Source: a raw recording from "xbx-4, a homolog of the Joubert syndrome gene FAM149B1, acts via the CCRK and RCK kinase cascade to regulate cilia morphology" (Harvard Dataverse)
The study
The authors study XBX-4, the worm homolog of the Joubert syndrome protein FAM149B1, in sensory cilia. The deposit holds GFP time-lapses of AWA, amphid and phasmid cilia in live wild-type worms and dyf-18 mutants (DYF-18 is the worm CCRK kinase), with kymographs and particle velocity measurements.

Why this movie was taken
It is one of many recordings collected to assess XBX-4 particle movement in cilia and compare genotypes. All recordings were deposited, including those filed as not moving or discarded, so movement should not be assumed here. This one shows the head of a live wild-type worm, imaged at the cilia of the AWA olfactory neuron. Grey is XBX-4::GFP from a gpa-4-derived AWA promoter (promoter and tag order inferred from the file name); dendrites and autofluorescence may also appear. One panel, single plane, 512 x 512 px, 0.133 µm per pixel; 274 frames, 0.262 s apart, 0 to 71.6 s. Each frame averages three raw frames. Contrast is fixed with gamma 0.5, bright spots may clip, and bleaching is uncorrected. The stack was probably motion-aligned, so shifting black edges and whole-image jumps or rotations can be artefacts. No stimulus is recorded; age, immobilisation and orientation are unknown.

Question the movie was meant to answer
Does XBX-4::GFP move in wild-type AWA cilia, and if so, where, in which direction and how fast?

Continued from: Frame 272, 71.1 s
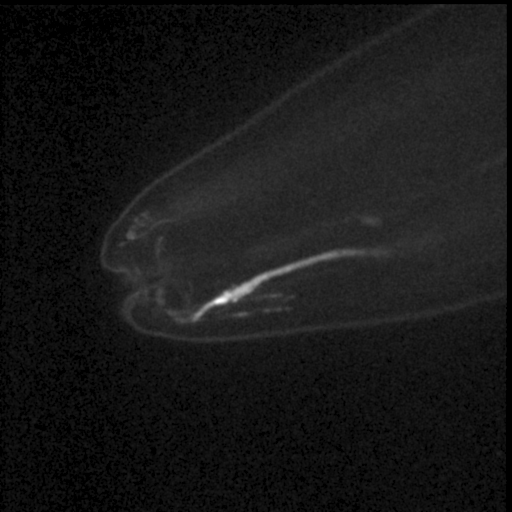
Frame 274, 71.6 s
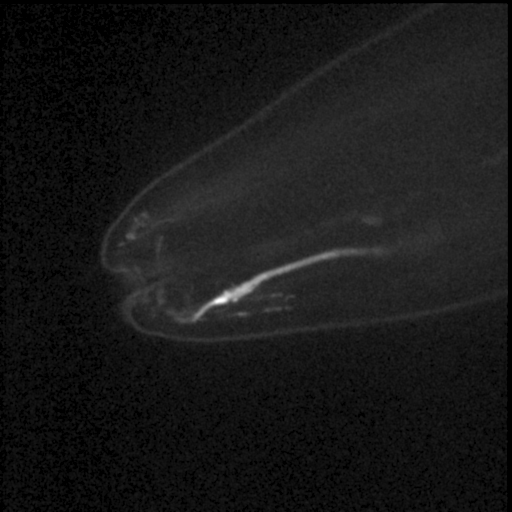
AWA ends the recording with its XBX-4 pool still at the probable ciliary base, the peak just in front of the side knob and the process ahead filled. This last half second adds little, because a pulse at the earlier 0.6 µm/s pace would advance only about 0.3 µm, and none can be followed.

The fainter structures soften slightly together: the arch near the upper lip and the curled strand beside the base dim, and the dendrite's rear end fades a little. Meanwhile, the edge of the lower lip where it borders the mouth becomes a clearer line, probably cuticle. Opposite changes in separate tissues within a few tenths of a second fit a small focal shift, not XBX-4 leaving the branches.

The overall reading is a stable basal pool, kept by retention or balanced exchange, from which a small fraction of XBX-4 travels outward along the stalk.

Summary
AWA is an olfactory neuron whose dendrite ends at the nose in a cilium with one short stalk and many fine branches [PMC3965213]. Cilia import their proteins: kinesin-2 carries IFT trains outward and dynein-2 returns them. Here XBX-4::GFP filled the anterior dendrite, peaked just in front of a side knob, probably at or near the ciliary base, and continued about 4 µm into a thinner stalk. That bulk pattern held from 0 to 71.6 s, by retention or by exchange with balanced arrivals and departures. The images are aligned on the base, so its fixed place in the field is no evidence; its unchanging shape beside the knob is.

On top of this pool, small pulses of XBX-4 ran outward along the stalk, from the front of the peak toward the nose, at about 0.6 µm/s. They were traceable at about 13 to 22 s and 41 to 59 s.

Two strands leave the stalk tip: an arch clearest at about 23 to 26 s, and a forward hook brightest from about 43 to 63 s, when the arch was gone. Neither showed an advancing end, so they are probably branches at different depths. Shared shifts of dendrite, second neurite and body wall (for example 14, 30 and 41 s) reflect head movement or realignment. Abrupt brightness changes near 43, 60.5 and 65 s reflect focus. The first frame alone was brighter across the whole field.

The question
Yes: XBX-4::GFP moves in this AWA cilium, within the stalk and outward from the base. Pooled over all frames, the speed is about 0.6 µm/s; single pulses range from roughly 0.5 to 0.9 µm/s. Each adds only about 3 to 6% to the local signal, which is why the process looks constant by eye. Inward movement does not rise clearly above the noise, although inward test pulses of 6% added to the data were usually recovered; fainter or sparser return traffic could be missed. No movement could be measured in the thin branches, where IFT protein OSM-6 is also very rarely seen moving in wild type [PMC11593760]. Between about 23 and 41 s and after 60 s, poor focus on the stalk limits what can be said. A second wild-type recording showed a weaker outward bias at 0.3 to 0.4 µm/s and a third showed none, so one worm should not set the speed.

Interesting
1. The outward pace is close to that of kinesin-II, about 0.5 µm/s and mostly active at the base and transition zone [PMC7018031], and below the 0.7 to 1.3 µm/s of other amphid trains. XBX-4 may ride IFT trains through a short, crowded stalk. Confidence is high that movement is outward, moderate for the speed, low for the motor. Image XBX-4 with an IFT marker in kap-1 and osm-3 mutants.

2. XBX-4 forms a compact peak in front of the side knob, with less in the dendrite behind. It may be docked at the transition zone or periciliary membrane, though a thicker process would also look brighter. Confidence is high for the peak, low for the compartment. Co-image a transition-zone marker and a cytoplasmic fluorophore, then use FRAP to separate retention from exchange.

3. Two beaded streaks run backward beside the dendrite, their main beads staying in place throughout. They could be AWA branches with fixed XBX-4 clusters, or autofluorescence. Confidence is low to moderate. Compare a z-stack with an AWA membrane marker against non-transgenic worms.

4. The fainter neurite carries a stationary swelling more than 20 µm behind the bright base. It may be a dendritic varicosity holding XBX-4 or just more volume. Confidence is moderate that it is a varicosity, low that the neurite is the other AWA; ASI is possible, since gpa-4 is also expressed there [PMC8377519]. Use cell-specific and volume markers.

